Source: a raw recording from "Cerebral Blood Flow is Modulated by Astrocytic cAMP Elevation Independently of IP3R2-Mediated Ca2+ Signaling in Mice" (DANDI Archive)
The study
Astrocytes wrap the brain's blood vessels. The authors ask whether a rise in astrocyte cAMP changes vessel diameter, and whether that needs calcium release through the IP3 receptor type 2 (IP3R2). In test mice, cortical astrocytes express bPAC, a bacterial enzyme that makes cAMP under blue light.

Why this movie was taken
It is one of many recordings, made as a comparison for the bPAC mice; it was not picked for what it shows and may be uneventful. Awake male control mouse, 12 weeks; the metadata list an Itpr2 mutant strain, so its exact IP3R2 genotype is unsure. Somatosensory cortex from above, one-photon macroscope. Albumin-mScarlet labels blood plasma, so surface vessels are bright. Left: fluorescence. Right: smoothed change from the first 14 s (mid-grey none, white brighter, black dimmer, ±5%). Bright lines along both walls of a vessel mean widening, dark lines narrowing; one of each means movement. Clip 0 to 89.4 s, 150 frames, about 0.6 s apart, each averaging 3 raw frames. Blue light 14.2 to 15.2 s; dimming of all vessels during it is light leak. Small sideways shifts were corrected and broad brightness changes divided out; slow, even vessel brightening can come from background bleaching. Scale not recorded.

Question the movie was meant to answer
In a control mouse, does vessel diameter or brightness change after the blue-light pulse, and if so when and in which vessels?

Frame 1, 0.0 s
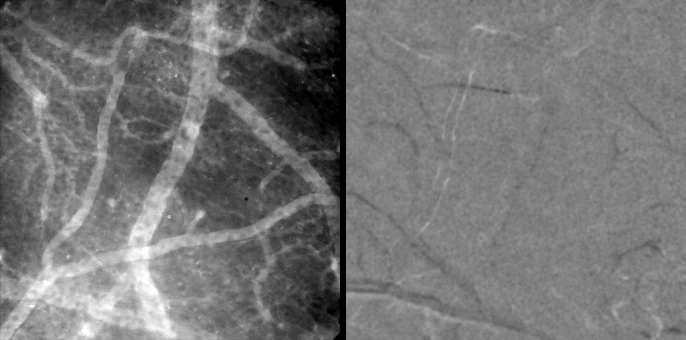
Pial vessels feed and drain the somatosensory cortex of an awake mouse, and albumin-mScarlet fills their plasma. The trunk entering at the lower left divides into two smooth, even branches, one running up the left side and one crossing the widest vessel, so these are probably arteries. That widest, mottled central trunk is probably a vein. In pial arteries generally, smooth muscle sets diameter and so blood flow, responding to neuronal activity, arousal and its own slow rhythm. Astrocytes, invisible here, wrap brain vessels with endfeet and can release signals that alter smooth-muscle tone. The blue pulse at 14 s would raise astrocyte cAMP in bPAC mice. This control should lack that enzyme, so the pulse tests for effects of light and for spontaneous vasomotion.

Before any light, tone is already fluctuating. The left arterial branch carries bright lines along both walls, so it is slightly wider than its own baseline average, while the central trunk shows almost no change. A thin vessel reaching toward that trunk is dark over one stretch and faintly bright beyond it, perhaps from shifting plasma and red-cell content rather than narrowing. Paired dark and bright edges at the lower left fit slight tissue movement. Any response must therefore exceed this resting variation.

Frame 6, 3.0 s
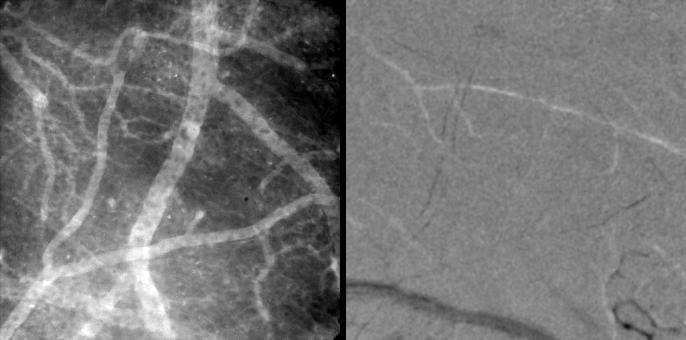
The probable arteries tighten slightly and spontaneously, since no blue light has been given yet. The left branch loses its wide state within about 0.6 s, and by 1.8 s thin dark lines follow its walls. They persist, somewhat weaker, to 3.0 s, and the branch crossing the vein shows only a fainter hint of the same. Smooth muscle has probably contracted a little, as in vasomotion or after a shift in arousal, but the movie cannot separate these. The central trunk stays almost unchanged, as expected of a vein with little active tone.

Smaller vessels change in content rather than calibre. The thin vessel turns from patchy to bright along nearly its whole length, extending past the trunk, while a small loop at the lower right darkens. Plasma-rich and red-cell-rich stretches passing through would explain such quick, opposite changes.

The blurred vessel at the lower left now dims across most of its width, so movement alone, as I suggested earlier, no longer explains it; changing blood content or calibre probably contributes.

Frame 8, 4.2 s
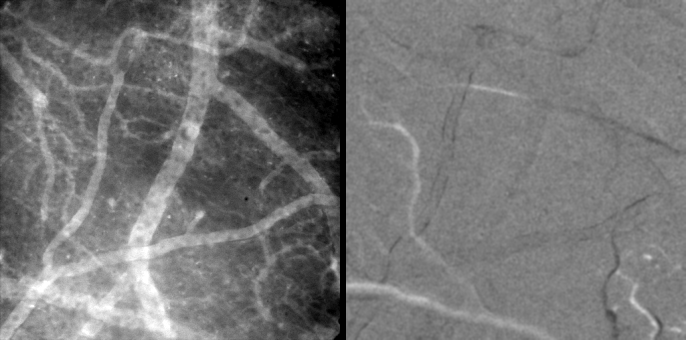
The left arterial branch holds its slight constriction, its paired dark wall lines now reaching down toward the fork by 3.6 s and remaining at 4.2 s. Narrowing that has lasted more than two seconds fits a sustained rise in smooth-muscle tone. The branch crossing the vein shows only weak, patchy dark edges. All this still precedes the blue light, so it is resting behaviour.

Blood content changes faster in other vessels. The blurred lower-left vessel stays dim until 3.6 s, then turns bright within about 0.6 s. A reversal that quick points to plasma-rich blood replacing red-cell-rich blood more than to dilation, though slight movement could contribute. A small vessel passing beneath the left artery brightens too and appears to join it, but the larger vessel is also bright away from that junction, so this tributary alone cannot explain it. The thin vessel stays bright before the trunk but darkens beyond it, and the lower-right loop becomes partly bright, which supports shifting contents.

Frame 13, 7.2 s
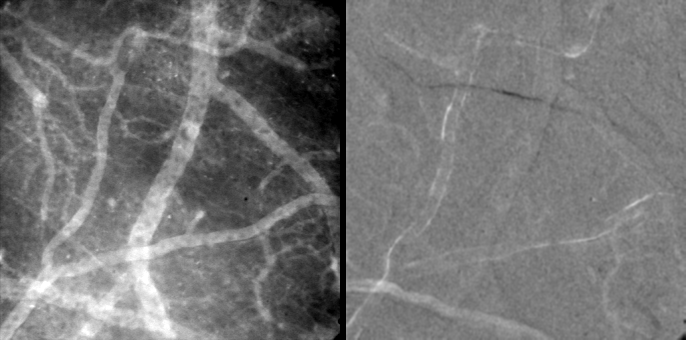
The probable arteries give up their mild constriction, then widen together, still seven seconds before the blue light. The left branch's dark wall lines fade by 4.8 to 5.4 s and it stays near baseline to 6.6 s. At 7.2 s it is about 8% wider, with bright lines along both walls, strongest in its upper part. The branch crossing the vein and the stem below the fork widen by about 4% in the same frame, and the left branch's own upper continuation, which arches over the upper vein, brightens too. Smooth muscle has probably relaxed across this connected tree, as in vasomotion or arousal. Onset within 0.6 s is not too fast for that: in awake mice, pial arterioles begin to dilate about 0.6 s after locomotion starts [PMC7556878]. Passive stretch by a pressure rise is also possible, and one frame cannot show whether the widening lasts. The central vein keeps its width, so blur or defocus does not explain the arterial change.

Contents keep changing separately: the thin vessel turns from bright to dark by 6.6 s, before the arteries widen, and the small tributary fades. That supports passing red-cell-rich blood rather than shared tone.

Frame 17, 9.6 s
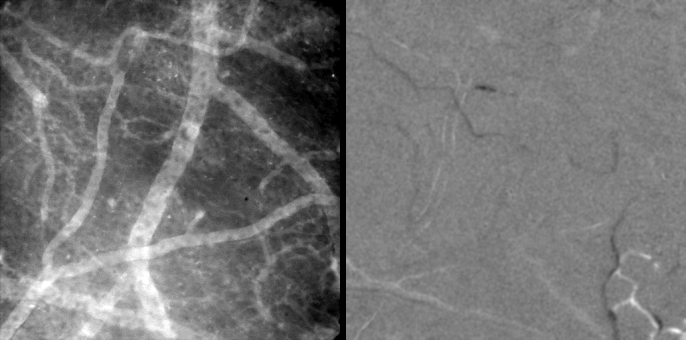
The probable arteries stay widened for about two seconds, then return toward baseline, still before the blue light. Paired bright lines persist along the left branch, about 9 to 10% wide of baseline through 9.0 s, and become clearer on the branch crossing the vein, about 5 to 6%. This persistence argues against a single-frame shift. By 9.6 s the left branch keeps about half of its widening and the crossing branch less. Smooth muscle has probably relaxed and is now regaining tone, as in vasomotion or after arousal, although a pressure change is not excluded. The central vein keeps its width and shows only a weak, one-sided dark edge, which fits slight movement.

Small vessels exchange contents on their own schedule. The lower-right loop's main limb is bright to 8.4 s and dark by 9.0 s, while its side branches brighten. Opposite changes in connected vessels fit separate red-cell-rich and plasma-rich streams better than a shared calibre change. The thin vessel clears from its vein end from 8.4 s, and its dark stretch shrinks to a short remnant beside the left artery by 9.0 to 9.6 s, probably as red-cell-rich blood is pushed toward the artery.

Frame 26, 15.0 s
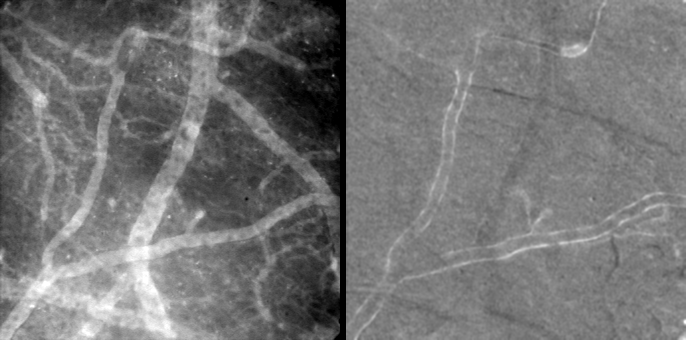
The probable arteries dilate together during the blue pulse, out of a slight constriction. By 13.2 to 13.8 s, before the light, paired dark lines follow the whole tree, narrowed by about 2 to 3%. At 14.4 s, just after the light comes on, that narrowing is almost gone. By 15.0 s paired bright lines run from the stem below the fork along both branches, two twigs off the crossing branch brighten, and so does the left branch's continuation over the upper vein. The left branch is about 9% wider than baseline, as in its earlier resting swing, but the crossing branch is about 10% wider, well beyond its earlier 6%. Light leak cannot draw such lines, and the vein shows only the even dimming expected of leak. The crossing branch's stronger lower edge and faint relief across the tissue suggest slight added movement.

Without bPAC, astrocyte cAMP is an unlikely trigger. A startle or visual arousal response, with neural relaxation of smooth muscle, could begin this fast, since awake pial arterioles start dilating about 0.6 s after running begins [PMC7556878]. Blue light can also relax arteriolar smooth muscle directly in mice without light-sensitive proteins [PMC5290324]. A pressure rise or a coincident spontaneous swing remains possible.

The lower-left vessel still alternates, dark then bright, independently of arterial tone.

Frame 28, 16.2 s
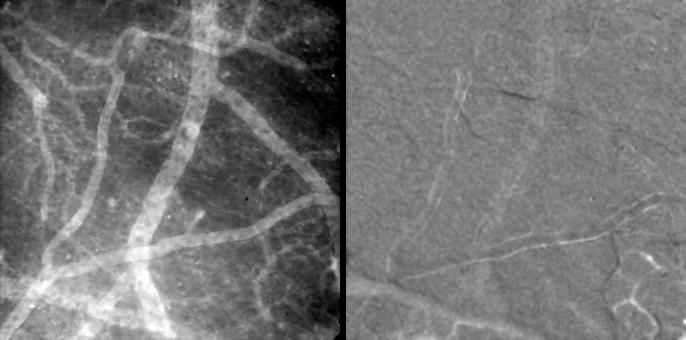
The probable arteries peak just past the end of the blue pulse, then lose about half or more of their dilation within about 0.6 s. At 15.6 s paired bright wall lines still follow both branches, about 12% wider than baseline on the left and 14% on the crossing branch, so light leak cannot explain the widening. By 16.2 s these are about 5% and 7%, and the crossing branch is bright mainly along its lower wall, where slight movement probably adds. The twigs and the left branch's continuation over the upper vein fade too. The swing is larger than the resting one from 7.2 s, most of all in the crossing branch, but briefer: about 1.4 s at half height against about 2.5 s. Smooth muscle has probably relaxed and recovered quickly, perhaps after a startle or brief movement. In awake mice, movement-driven arterial dilation follows neural activity rather than heart rate or other peripheral factors [PMC8802326]. A pressure rise, a direct light effect and coincidence all remain possible here.

The lower-left vessel and the lower-right loop turn bright as the arteries narrow, probably through plasma-rich blood, as before. The central vein brightens only faintly and evenly and keeps its width, so venous widening is not shown.

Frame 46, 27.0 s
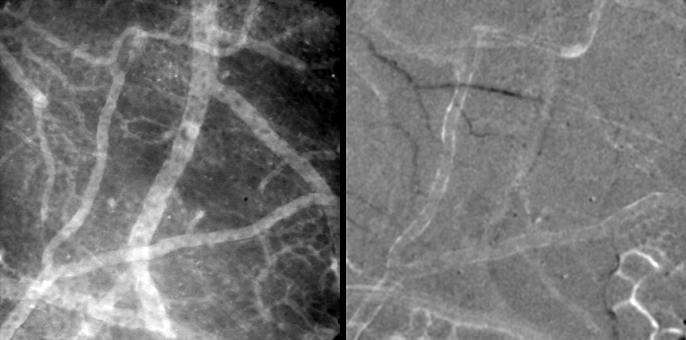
The probable arteries let the dilation seen around the pulse go, then widen again about 12 seconds after the light ended. By 18.0 s their paired wall lines are gone. Until 25.2 s they show mostly faint, even brightening, which background bleaching could cause. By 27.0 s bright lines again follow both walls of the left branch, from below the fork to its upper bend, and the continuation over the upper vein brightens too. The crossing branch widens more weakly, with faint edges and a stronger upper wall toward its far end.

Smooth muscle has probably relaxed across the connected tree, through vasomotion or arousal. A delayed light effect remains possible, but similar widening before the pulse favours a spontaneous event. The central vein has only a one-sided dark edge, so venous widening is not shown.

The thin vessel is dark near the trunk in each view, and by 27.0 s over a longer stretch, with fine side branches. Such persistence fits a sustained red-cell-rich stream better than brief passing stretches, though narrowing is possible. The lower-right loop brightens again, independently.

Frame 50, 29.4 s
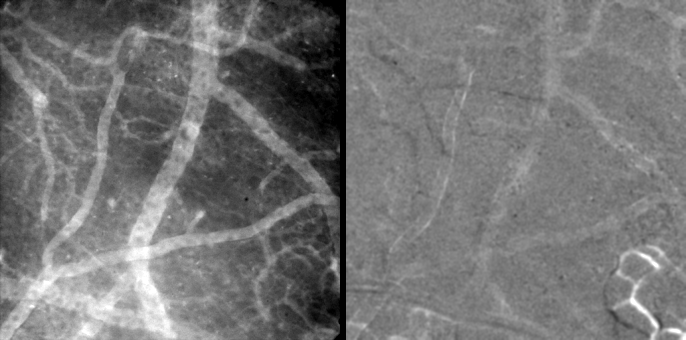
The probable arteries widen to a peak together, then regain most of their tone within about 1.2 s. At 27.6 to 28.2 s paired bright lines follow the stem below the fork, both branches, the continuation over the upper vein and a side branch at the top of the left artery. The left branch reaches about 16% above baseline and the crossing branch about 9%. They weaken by 28.8 s, and by 29.4 s mainly the left branch keeps faint lines, stronger on one wall, so slight movement may add to what remains. Smooth muscle has probably relaxed and contracted across the tree. The left branch widens more than it did at the pulse, so the pulse response was not unusually large there. It differed in other ways: it was briefer, about 1.4 s at half height against 2 s now, and strongest in the crossing branch. Recurring vasomotion or arousal therefore explains this later swing better than a delayed light effect, but does not settle the cause of the earlier one. The central vein brightens only faintly, without paired wall lines.

The thin vessel's dark stretch shrinks by 28.2 s and partly returns, so its red-cell-rich stream is intermittent. The lower-right loop stays bright as the arteries narrow, so its contents again vary independently of arterial calibre.

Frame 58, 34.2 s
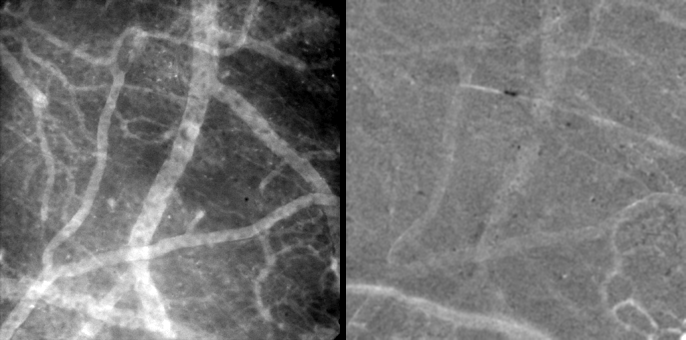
The probable arteries finish regaining tone and show no new clear dilation. Their wall lines are gone by 30.0 s. Both branches then stay near baseline and by 33.6 to 34.2 s brighten faintly across their width, as does the central vein. Without clear paired edges along most of their length, this fits background bleaching or higher plasma fluorescence better than smooth-muscle relaxation.

Meanwhile, small vessels redistribute their blood. The lower-right loop loses its strong bright arch by 31.2 s, and at 31.8 s the limb rising toward the crossing artery brightens instead, fades by 33.6 s and returns at 34.2 s. Plasma-rich blood is probably switching between connected paths at branch points, where red cells generally divide unevenly. The thin vessel turns from dark to bright, first beyond the trunk, leaving one short dark remnant; this weakens lasting narrowing as an explanation. The lower-left vessel also turns from dark to bright by 33.6 s, without matching arterial dilation.

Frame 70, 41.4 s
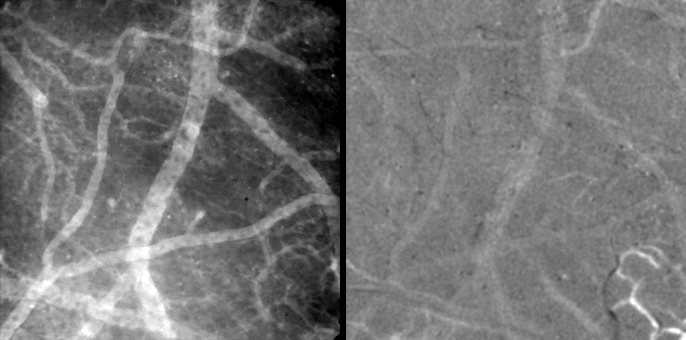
The probable arteries keep close to their resting calibre and show no sustained dilation through 26 seconds after the light ended. Near 39.0 s both branches widen briefly by about 4%, with faint edges, but this is gone or nearly gone by 40.2 s and is much weaker than the earlier swings. Smooth-muscle tone is probably fairly steady, with small fluctuations. The central vein stays faintly and patchily bright without paired wall lines, so widening is not shown.

Small vessels keep redistributing plasma and red cells. In the lower-right loop, a branched set of vessels brightens from 36.6 s and strengthens to 41.4 s, when part of the limb rising toward the crossing artery, bright at 34.2 s, is dark. These opposite changes support plasma-rich blood switching between connected paths. The lower-left vessel alternates within about a second; at 39.0 s it carries narrow parallel bright streaks, probably incompletely mixed streams from its tributaries. The left artery's continuation brightens at its bend beside the upper vein from 39.0 s and stays bright after the small dilation fades, so plasma content or slight movement fits better there than lasting relaxation. The thin vessel loses its bright stretch by 41.4 s.

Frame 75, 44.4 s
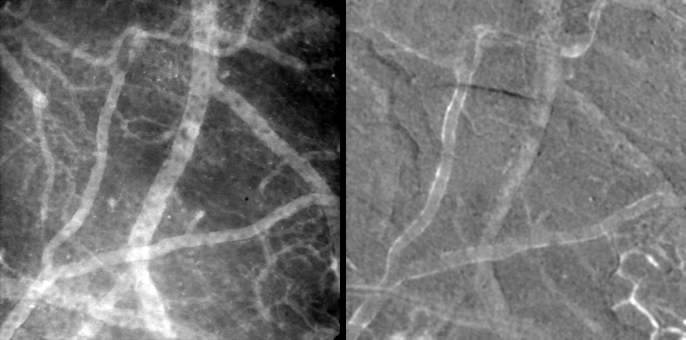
The probable arteries dilate again, about 28 seconds after the light ended, and this time the left branch goes first. It is about 4% wider than baseline at 43.2 s, shows paired wall lines at 43.8 s and reaches about 12% by 44.4 s, when the crossing branch and the stem below the fork have widened by only about 6%. The side branch at the top also shows bright edges. Smooth muscle has probably begun to relax in the left branch and is following elsewhere, although the other vessels may simply respond less. Widenings near 7, 15, 27 and now 44 s are unevenly spaced, which fits arousal or movement bouts better than a regular vasomotion rhythm, and shows that such swings need no light. The central vein has a one-sided dark edge, so slight movement or displacement accompanies this, but venous widening is not shown.

The thin vessel darkens from 42.6 s near the vein and extends to the left artery by 43.2 s, as arterial dilation is only beginning, probably as red-cell-rich blood fills it. The lower-right loop fades, then brightens again from 43.2 s.

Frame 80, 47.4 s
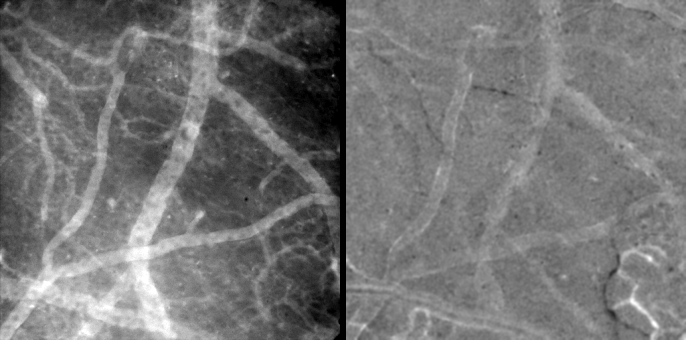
The probable arteries dilate across the whole tree, hold for about 1.2 s, then regain most of their tone. From 45.0 to 46.2 s, paired wall lines follow both branches, the stem below the fork, the side branch at the top and the continuation over the upper vein. The left branch peaks about 18% above baseline, the stem 15% and the crossing branch 13%. They weaken by 46.8 s, and at 47.4 s the left branch is still about 7% wide of baseline, the others less. Smooth muscle has probably relaxed and re-contracted, perhaps with arousal or movement. This swing is larger than the one at the pulse in the left branch and stem and similar in the crossing branch, and it lasts longer, so spontaneous variation can reach the size seen then. The left branch reached half its peak about 0.5 s before the crossing branch and stem, a real lead rather than easier detection. Earlier swings began together within a frame, so a regularly spreading wave is not shown. The central vein still lacks paired wall lines.

In the lower-right network, the limb rising toward the crossing artery darkens by 46.8 s while neighbouring branches stay bright. Its dark line interrupts the artery, so it probably carries red-cell-rich blood over it. The thin vessel's dark stretch fades.

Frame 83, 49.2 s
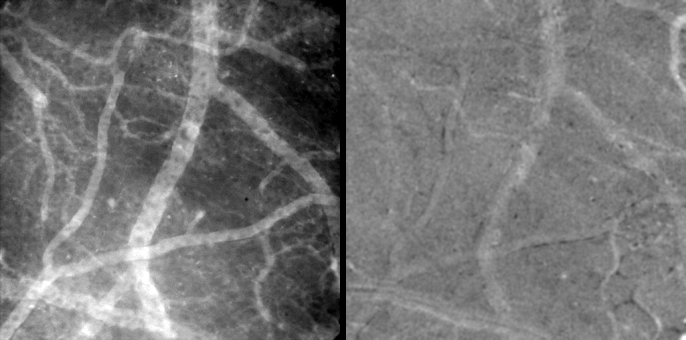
The probable arteries finish regaining tone and dip slightly below rest, about five to six seconds after this dilation began. Both branches lose their even brightening by 48.6 s. At 49.2 s the left branch carries dark edges in its upper part and the crossing branch a dark line mainly along its lower wall; both are about 2 to 3% narrower than baseline, while the stem below the fork changes less. Smooth muscle has probably overshot into a mild constriction, about as large as the one in the opening seconds. The one-sided line suggests slight movement adds on the crossing branch. The central vein brightens faintly across its width without paired wall lines, which fits plasma content or bleaching rather than widening.

The lower-right network reverses its blood content within about 1.2 s. Until 48.0 s the limb reaching the crossing artery is dark and its neighbours bright; the contrast is largely gone by 48.6 s, and by 49.2 s the limb is bright and some lower branches are dark. Plasma-rich blood has probably switched paths again, arguing against lasting narrowing of that limb. The thin vessel also turns from dark to bright over separate stretches, including its vein end, and a small loop between the left artery and the vein brightens.

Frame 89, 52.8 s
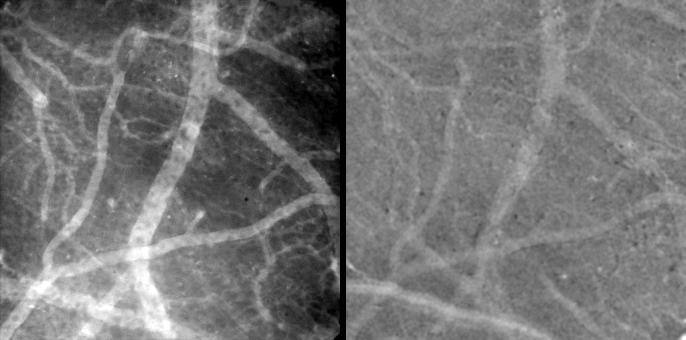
The thin vessel fills briefly with plasma-rich blood while the probable arteries return from slight constriction to resting calibre. At 49.8 s it is bright beyond the central vein and in its half nearest the vein. By 50.4 s its end at the left artery and the stretch past that artery are bright too, leaving a short dark remnant between them. By 51.0 s bright blood reaches from past the left artery most of the way to the vein, and the far side of the vein is at its brightest; that far stretch is lost by 51.6 s. The part near the left artery stays bright slightly longer and fades by 52.8 s. Filling from both ends around a remnant suggests that plasma-rich blood enters from two connected sources rather than sweeping through in one direction, though 0.6 s sampling may be too slow to prove it. A dilation so fast and confined to one vessel is less likely.

In the lower-right loop, the lower ring stays dark to 51.6 s and then clears, probably as red-cell-rich blood leaves. The lower-left vessel turns bright from 52.2 s.

The arteries and central vein brighten faintly across their widths by 52.8 s without paired wall lines, so dilation is not shown; plasma content or bleaching fits. The arteries' dark edges are gone by 50.4 to 51.0 s as their width recovers, which fits a brief dip in calibre, with perhaps a little movement.

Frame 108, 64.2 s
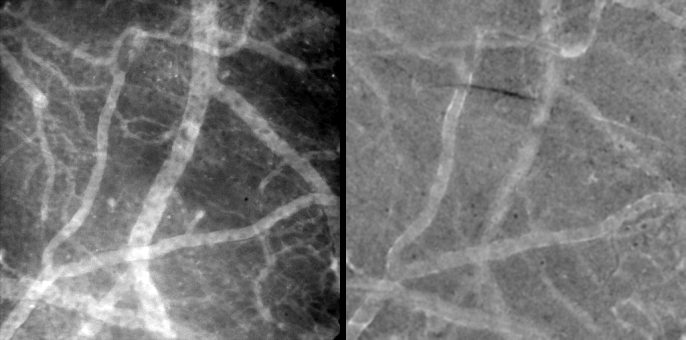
The probable arteries dilate together again about 49 seconds after the light ended, following a long quiet spell. Through 62.4 s they show only faint, even brightening, which bleaching or plasma content could cause. By 64.2 s paired wall lines follow the left branch, and edges also brighten on the crossing branch, the trunk below the fork and the continuation over the upper vein. One edge is much stronger at that continuation's bend, so slight movement probably adds there. Smooth muscle has probably relaxed across the tree, perhaps with arousal. Another widening this late further favours spontaneous events over a specific light effect. The central vein still lacks paired wall lines.

The thin vessel darkens near the vein from 54.6 s, reaches the left artery by about 60 s, weakens, then strengthens again at 64.2 s. Red-cell-rich blood probably fills it, well before the arteries widen, although narrowing is possible. The loop between artery and vein and the lower-right limb brighten to 56.4 s, then fade, as plasma-rich blood probably passes on.

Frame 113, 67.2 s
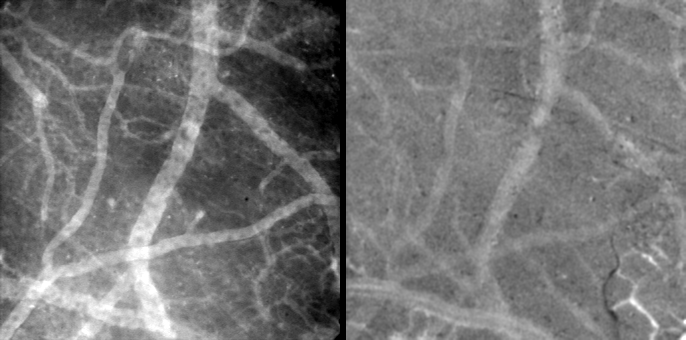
The probable arteries complete a rapid dilation, then regain their tone a little more slowly. Paired wall lines sharpen abruptly by 64.8 s along both branches, the stem below the fork, the continuation over the upper vein and the side branch at the top. The left branch holds a peak about 16% above baseline, and the other two about 12 to 13%, to 65.4 s. They narrow from 66.0 s and by 67.2 s only faint, mostly even brightening remains. Smooth muscle has probably relaxed across the tree, perhaps with arousal or movement; the onset is no faster than in other swings, and a pressure rise is not excluded. So strong a swing 50 s after the light shows again that the tree can dilate this much without it. The central vein brightens evenly without paired lines.

The thin vessel's dark stretch peaks with the dilation, nearly clears by 66.0 s and faintly returns. It also darkened before several earlier dilations and cleared during or after them, so its contents may be less independent of arterial flow than I suggested.

In the lower-right network, the ring brightens from 65.4 s while the limb toward the crossing artery darkens, probably as plasma-rich blood switches paths again.

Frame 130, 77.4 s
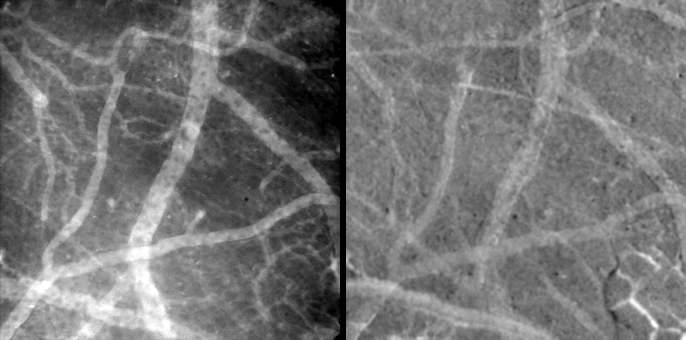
The probable arteries settle near resting calibre, with no dilation as large as those before. Near 72.0 to 72.6 s both branches and the stem below the fork widen together by about 4 to 5%, with slight edges on the crossing branch, and by 77.4 s they are again about 3% wide of baseline. Smooth-muscle tone is probably fluctuating gently, while bleaching or plasma content raises the signal evenly.

The lower-right network instead switches its blood between paths. The limb toward the crossing artery is dark and the ring bright at 67.2, 73.8 and 77.4 s. At 69.0 s the limb is bright and the ring largely faded, and at 75.6 s the ring stays bright without the dark limb. Returning to the same patterns fits plasma-rich and red-cell-rich streams re-dividing at branch points, with no large arterial swing needed.

The thin vessel is dark from left artery to vein at 69.0 s, clears by about 75 s and turns bright across the vein by 77.4 s. Only the small widening near 72 s follows that darkening, so the link to large arterial swings I suggested weakens. The central vein shows a faint edge at 77.4 s, too slight to establish widening.

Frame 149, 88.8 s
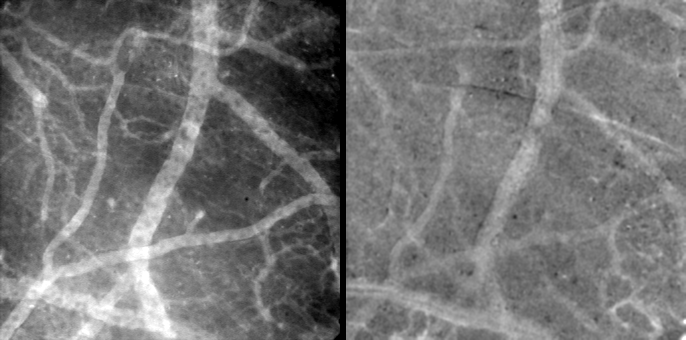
The lower-right network again switches its blood between paths while the probable arteries stay near resting calibre. The ring is brightest near 79.2 s with the limb dark; both weaken by 82.8 s, return at 84.6 to 85.2 s, fade by 86.4 s and return once more at 87.6 to 88.2 s. By 88.8 s the ring is fading and the limb is bright. Plasma-rich and red-cell-rich streams are probably re-dividing at branch points, and the limb's reversal argues against lasting narrowing.

The thin vessel loses its bright fill by 79.8 s and partly regains it to 81.6 s. It is then dark toward its vein end at 82.2 s, dark beside the left artery with its vein end bright at 82.8 to 83.4 s, briefly clear at 84.0 s, and dark to the vein by 84.6 to 85.2 s. The dark stretch therefore probably moved toward the artery first, though contents turning over this fast at 0.6 s sampling leave direction uncertain, and flow may reverse or be fed from both ends.

The arteries widen weakly at 82.8 s, by about 4 to 6% in both branches and the stem below the fork, and settle by about 84 s. The central vein brightens evenly, which fits bleaching. Near the clip's end, no sustained diameter change has followed the light, and the arteries' brief swings before and after it show that their tone varies spontaneously.

